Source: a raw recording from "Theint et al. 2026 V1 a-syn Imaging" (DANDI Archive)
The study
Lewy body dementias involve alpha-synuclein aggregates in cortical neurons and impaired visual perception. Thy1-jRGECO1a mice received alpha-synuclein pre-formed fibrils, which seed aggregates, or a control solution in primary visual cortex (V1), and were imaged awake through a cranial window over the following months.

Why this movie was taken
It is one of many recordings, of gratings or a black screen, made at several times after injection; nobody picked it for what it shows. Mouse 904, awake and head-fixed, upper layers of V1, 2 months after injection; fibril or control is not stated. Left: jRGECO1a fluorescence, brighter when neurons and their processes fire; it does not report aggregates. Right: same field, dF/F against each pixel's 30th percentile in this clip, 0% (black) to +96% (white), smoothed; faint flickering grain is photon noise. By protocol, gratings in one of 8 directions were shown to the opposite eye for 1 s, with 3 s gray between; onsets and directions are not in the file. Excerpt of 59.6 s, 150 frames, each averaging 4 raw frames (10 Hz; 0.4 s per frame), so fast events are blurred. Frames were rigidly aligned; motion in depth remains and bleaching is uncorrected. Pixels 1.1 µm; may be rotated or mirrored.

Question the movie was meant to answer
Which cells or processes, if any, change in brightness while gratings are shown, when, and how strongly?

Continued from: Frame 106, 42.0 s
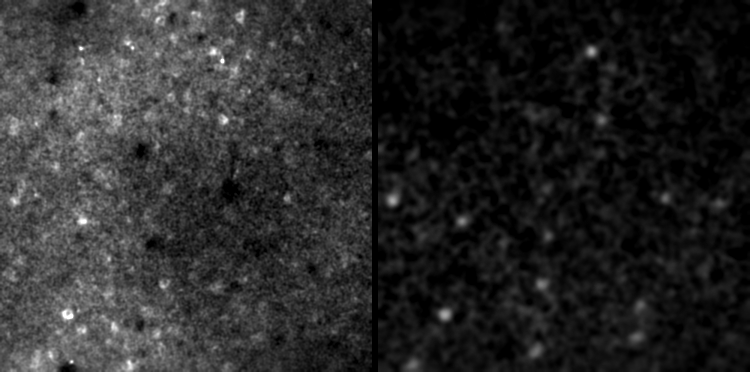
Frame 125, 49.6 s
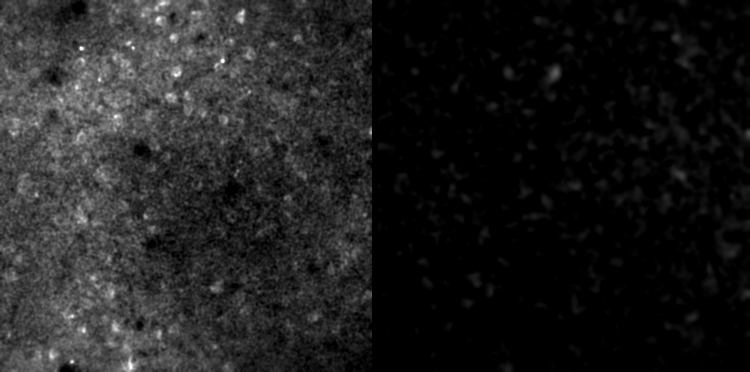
The network went through quiet and sparse firing, then another recruitment that has now nearly subsided. From 42.4 to 43.6 s fine puncta lost up to a third of their contrast, so the tissue shifted in depth, and the end of the 42.0 s group is partly hidden by that. By 43.2 s most of it was near baseline, leaving a few edge somata. A different scattered set was active at 44.0 to 44.4 s, only weak spots at 45.6 s, and a few new cells at 47.2 s, all without raised neuropil, as individual spike bursts would produce. A modest, diffuse neuropil rise at 46.0 s had hardly any strong somata.

At 48.4 s neuropil rose field-wide from about -2% to +9%, and at least three somata from 42.0 s returned more weakly, probably because shared input recruited some of the same cells. By 49.6 s one soma is modestly raised, with weak neuropil signal left mainly in one half.

The 48.4 s rise falls in the usual part of the 4 s cycle, and the edge soma with the 4 s rhythm rose weakly at 43.2 s and again at 47.2 s, keeping its own, later place in that cycle. The responses are weaker here than before, so locking to the stimulus seems to vary in strength.

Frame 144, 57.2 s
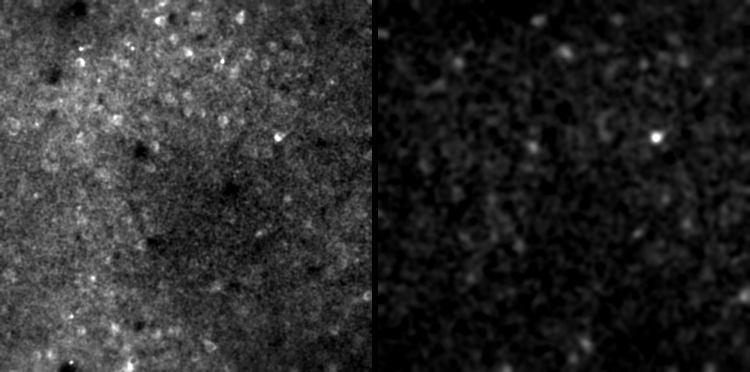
The network kept passing activity among small sets of neurons, fell almost silent, and is now being recruited broadly. At 50.0 s neuropil jumped field-wide by about 12% with only two clear somata. At 50.8 s the edge soma with the 4 s rhythm was strong again, 3.6 to 4 s after its last firing, and two distant cells were active. All three were quiet by 52.0 s; one soma fired alone at 52.4 s, neuropil rose again at 52.8 s, and a different group rose weakly in one half at 53.6 s. Puncta softened briefly at 53.2 s, so changes at that moment are uncertain. By 56.0 s only a few neighbouring somata at the edge stood out, one triangular and strong, while the rest of the tissue lay at or below baseline.

Recruitment then built up from 56.4 s, when a single soma was strong. One previously quiet soma with a short process, probably a proximal dendrite, is now near the top of the dF/F scale, consistent with a spike burst. Several others are weaker and neuropil is raised field-wide, excluding bleaching as the sole cause of the 56.0 s low. Landmarks are sharp, so shared input fits best.

Neuropil rises at 48.4, 50.0, 52.8 and 57.2 s all fall within the same 1.6 s of a 4 s cycle, as stimulus-linked drive would produce.

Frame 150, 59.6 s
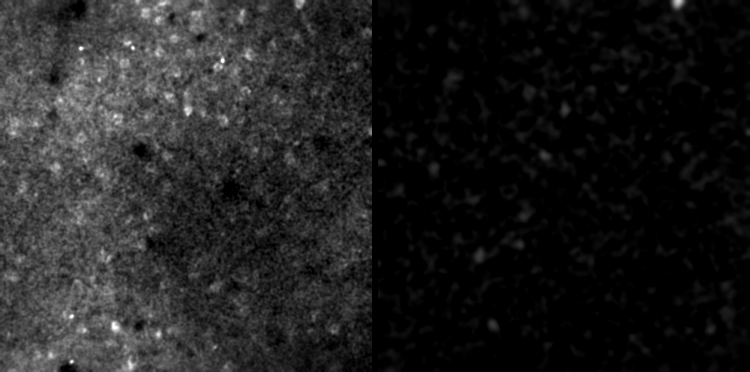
The network fell silent, then fired as a short relay of neurons. At 57.6 s neuropil dropped field-wide with landmarks still in focus, while the soma with the process was only dimming and another had brightened; by 58.0 s both were near baseline.

A different soma, already outlined in raw fluorescence at 58.0 s, rose weakly at 58.4 s, reached the top of the dF/F scale at 58.8 s and faded through 59.2 s to a faint remnant. This graded rise and fall, in a cell that stayed in view, is strong evidence for a real spike burst followed by calcium clearance. It is the same cell that flared at 6.8, 26.8 to 27.2 and 38.8 to 39.2 s, so its strong events are separated by multiples of 4 s. The haze around it may be nearby dendrites or scattered light. An edge soma peaked with it; another cell followed at 59.2 s, and one at the opposite edge is strong now.

Neuropil was only slightly raised at 58.8 s, about +4%. These cells thus fire at a set point late in the cycle, after the main population wave. Single cells can reach about +100% or more, usually for under a second, and their 4 s timing makes grating-linked firing likely, although its direction and delay from onset stay unknown.

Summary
In V1, spikes open calcium channels; calcium brightens jRGECO1a, which in Thy1-jRGECO1a mice dims by half in under 0.2 s (PMC6181368). Through the 59.6 s, this patch of cortex alternated between near-silence, relays of single neurons and broader recruitment. Scattered somata fired over raised neuropil around 0.4, 9.2, 16.8, 22.0, 24.8, 30.0, 32.8, 42.0, 48.4 and 57.2 s, whereas at 20.4 s a small cluster of neighbours led. About 90% of somatic events lasted 0.8 s or less, and close neighbours often peaked at different times.

The activity had a 4 s rhythm, the length of one stimulus cycle. Neuropil was higher between 0.4 and 2.0 s of each 4 s than in the rest in 13 of 15 cycles, and about 68% of somatic onsets fell in that half. Landmarks stayed in focus through most bursts and collapses; clear shifts in depth occurred only around 6.4 to 9.2, 42.4 to 43.6 and 53.2 s.

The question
Yes, in part. More than a hundred soma-sized sites brightened, about 15 of them to +100% or more; neuropil rose diffusely by up to about 17%, with a cycle-averaged swing near 10%. The 4.0 s period was the strongest one tested in neuropil and cells, and a black-screen recording of this mouse at 6 months showed no such peak, so much of the activity is probably grating-linked. Some cells kept their own place in the cycle: one edge soma peaked near 7.2, 11.2, 19.2, 31.2, 39.2, 47.2 and 51.2 s.

The movie does not show which moment is grating onset or which direction any cell prefers. Activity outside the rhythm may be spontaneous or state-related. Nothing here separates fibril from control.

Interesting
1. The neuropil response had two humps about 1.2 s apart, and a few cells fired about 0.8 s later still. Onset and offset responses to a 1 s grating could explain the humps; a late reactivation after a flashed grating is also known in awake mouse V1 (PMC4537103). The timing is fairly secure, the labels are guesses. Logged onsets and gratings of different durations would decide.

2. Several tiny, very bright puncta persisted from 0.0 to 59.6 s with little dF/F. They may be lysosomal indicator, which accumulates in these mice (PMC6181368), or lipofuscin. Their persistence is clear, their identity a guess; they cannot be called synuclein aggregates. Emission spectra, then staining for LAMP1 and phosphorylated synuclein in relocated tissue, would test this.

3. Neuropil followed the cycle while the active cells changed, and the same set did not return after eight cycles, as it did in another mouse's recording. Neuropil is known to respond to gratings more reliably than nearby somata in mouse V1 (PMC5519560). Random direction order, weak tuning or variable responses could each explain the turnover. Repeated trials with logged directions, running and pupil size would separate them.

